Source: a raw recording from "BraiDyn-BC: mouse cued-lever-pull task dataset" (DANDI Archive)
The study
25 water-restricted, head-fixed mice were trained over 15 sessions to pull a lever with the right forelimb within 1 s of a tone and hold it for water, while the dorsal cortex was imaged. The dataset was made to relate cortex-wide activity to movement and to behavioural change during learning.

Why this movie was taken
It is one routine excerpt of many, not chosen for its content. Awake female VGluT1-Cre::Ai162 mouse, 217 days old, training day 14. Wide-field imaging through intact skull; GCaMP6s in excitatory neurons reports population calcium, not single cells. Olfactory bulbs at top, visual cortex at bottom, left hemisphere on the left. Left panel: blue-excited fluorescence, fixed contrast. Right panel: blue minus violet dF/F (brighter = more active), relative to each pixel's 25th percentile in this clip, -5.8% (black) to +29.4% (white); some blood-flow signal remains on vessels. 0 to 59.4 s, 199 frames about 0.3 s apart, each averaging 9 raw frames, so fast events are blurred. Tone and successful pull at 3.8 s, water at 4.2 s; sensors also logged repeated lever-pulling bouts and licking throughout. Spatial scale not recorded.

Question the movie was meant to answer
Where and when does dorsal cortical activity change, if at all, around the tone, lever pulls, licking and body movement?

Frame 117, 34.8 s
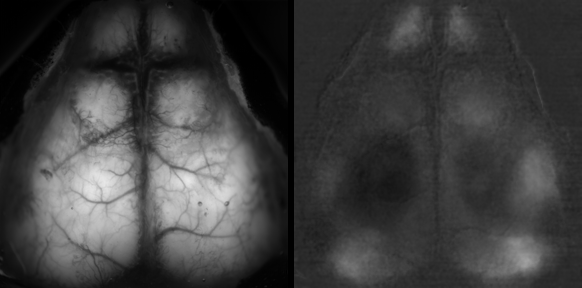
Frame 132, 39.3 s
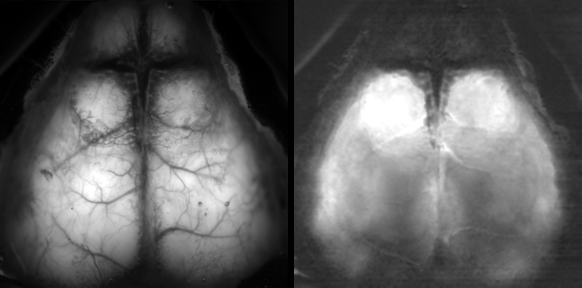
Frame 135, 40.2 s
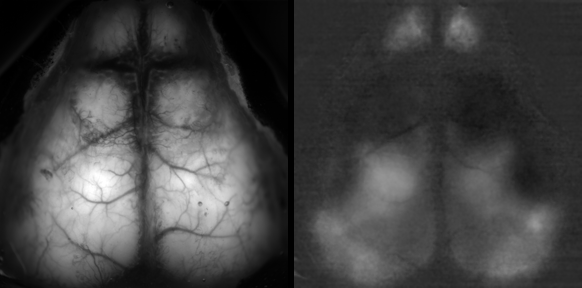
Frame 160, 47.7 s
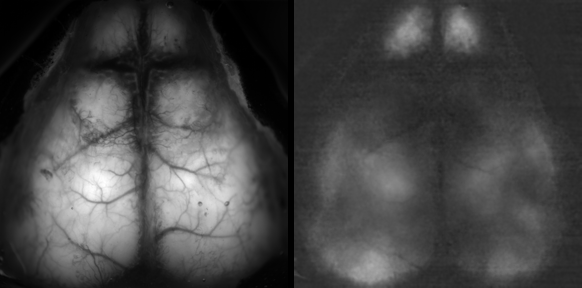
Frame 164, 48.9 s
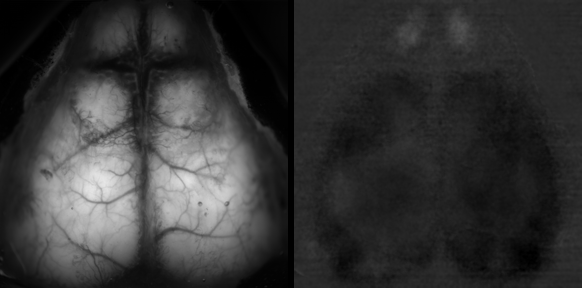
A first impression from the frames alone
Probable whisker network and limb network show near mirror-image maps, as if competing. Frames: at 32.1 s the central foci are active while paired medial frontal spots and paired lateral patches sink together. At 34.8 s the pattern partly reverses: both central foci are low while a right medial frontal spot and a right lateral patch stand out. The 32.1 s layout recurs at 50.4 to 50.7 s with the same frontal pair and a compact right lateral dip. The notes treat the whisker dips and the frontal-retrosplenial state as separate items. Knowledge: frontal whisker motor cortex and barrel cortex are reciprocally connected. Inference: both items may be opposite phases of one switch between a whisking or orienting mode and a limb mode. Caution: zero is each pixel's 25th percentile, so a dip means the pixel is in its lowest quarter and does not prove inhibition.

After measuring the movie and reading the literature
Central cortex outlasts frontal cortex after most pulls
A few frames of this mouse's brain movie do look like mirror images, but frontal, lateral and central cortex mostly rise and fall together, with the central (probably limb) part staying active longest after most lever-pulling bouts, so the movie does not show a whisker network competing with a limb network.

Missing tests first: there is no atlas registration, no whisker or paw video and no separate violet movie here, so 'whisker', 'limb' and any cause are inference.

In this mouse, bouts of pulling and licking light up most of dorsal cortex every few seconds. At 32.1 s, and more weakly at 50.7 s, two central foci are bright while medial frontal spots and lateral patches are low; at 34.8 s the picture partly reverses. The frames are as described, but the reverse is mostly right-sided, lasts two to three frames, and coincides with the largest, still tiny, image shift (0.063 px). Each layout occurs in 5 of 199 frames; all three regions are low together in 30.

A whisker-limb switch is not supported. Raw correlations are positive: frontal-lateral +0.85, frontal-central +0.49, lateral-central +0.74. Opposition appears after removing the global mean: -0.75 frontal-central, but only -0.33 lateral-central, ordinary for random pairs. Raw frontal-central is positive in 5 of 6 movies, and lateral-central is positive in 6 of 6, raw or given frontal activity. The supposed whisker sensory patches are therefore not opposed to the central foci. The reader listed dependence on global removal as a refutation.

The better-supported part is order of decay. Central cortex falls to half later than frontal in 14 of 14 measurable bouts here and 39 of 43 across five task movies from three mice (19 of 62 bouts unmeasurable). All five opposed frames here lie on falling phases. I give this about 55% as the main cause.

Evidence against it: central peaks later in only 40 of 62 bouts (3 of 12 on day 4); a lag model misses 32.1 and 34.8 s; opposed frames in other movies are only partly on falling phases; decay correction leaves the negativity; frontal-central stays negative given lateral cortex in 5 of 6; and mouse #109 is raw-negative (-0.38). The single rest-movie bout does not show the order. My earlier time-shift argument proved symmetric and is withdrawn. Independent face and limb movements remain possible.

Processing: averaging nine raw frames blurs events within 0.3 s, so lags of one frame are barely resolved. The 25th-percentile zero makes 'dips' relative but does not alter correlations. Scattered light through the skull can raise positive correlations. One minute per session may not represent the session. Blood flow is unlikely: blue alone shows the pattern and estimated violet does not.

The nearest paper is the dataset's own: after a pull, secondary motor cortex recovers quickly while primary motor and limb somatosensory areas stay raised. Only the counts are added.

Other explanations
1. By-product of removing the global mean (about 20% as main cause; contributes anyway). For: sign flips only on removal in 5 of 6 movies; lateral-central -0.33 is ordinary for random pairs. Against: frontal-central is below at least 97% of random pairs in 6 of 6, and survives an outside global (-0.53; main only).
2. Face/whisker and limb movements occurring at partly different times, no competition (about 20%, compatible with the lead). Frame 117 could be a brief left-sided face movement or twitch: left-right asymmetries of frontal and lateral co-vary (r 0.69). Untested; the needed video is not in these files.
3. True switch between whisker and limb networks (about 5%). For: frontal and lateral couple after global and central removal in 5 of 6 movies (+0.42 to +0.74); frontal-central is negative given lateral, without global removal, in 5 of 6 (-0.25 to -0.43, rest +0.05); raw -0.38 in #109. Against: raw frontal-central positive in 5 of 6; lateral-central positive in 6 of 6 raw (+0.31 to +0.75) and 6 of 6 given frontal (+0.21 to +0.72), so the lateral half is not opposed to the central foci; raw correlation stays +0.54 in the main movie on both rising and falling phases; all-low frames outnumber opposed ones 30 to 5 in the main movie, but 15 to 16 at rest. In #109 the medial spot is uncoupled from lateral (-0.07) and the coupled spot (+0.87) rises with central (+0.40).
4. Blood flow, image motion or display (<3%): checks.

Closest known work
Nearest: PMC12307678 (opened): same dataset; frontal recovers early while primary motor and limb somatosensory activity stays up. What is left as new: only per-bout counts in six clips and the lateral patches' order; no new principle.
PMC8285666 (opened): orofacial cortex transiently falls, then whisker, tongue/jaw and limb/trunk areas rise. Differs: whisker-cued licking; the falling area is tongue/jaw. Gives wM1 AP 1.0, Lat 1.0 mm.
PMC5328594 (opened): barrel neurons' spike-triggered maps light barrel and motor cortex of both hemispheres, with hindlimb as reference. Same: barrel-frontal pairing expected. Differs: no opposition claimed.
PMC7332290 (opened): tongue, whisker and hindlimb correlation maps with global regression 'to emphasize local networks'. Differs: no switch claim.
PMC9976616 (opened): global regression as a routine step.
PMC9671502 (opened): self-initiated lever pulls, limb/barrel/motor components. Differs: pre-movement decoding.
PMC4923135 (abstract only): global regression may introduce spurious negative correlations; human fMRI.
PMC6608481 and PMC9808917 could not be opened.

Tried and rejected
Time-shift test: moving frontal by -3 to +3 frames gives 0.02, -0.25, -0.56, -0.75, -0.53, -0.18, 0.10, symmetric, and the other five movies are also most negative at zero shift; it cannot support a lag, so it is withdrawn as evidence. Decay correction (tau 0.8, 1.5 s): negativity after global removal remains in 6 of 6. Circular shifts: raw frontal-central is not unusually negative in 5 of 6 movies; in #109 3% of shifts are as low. Fixed-lag model: fits frames 169 and partly 170 (9.0 and 6.7 predicted, 10.3 seen in both), fails 108 and 117. Atlas registration, whisker/paw video, true violet movie: could not be run.

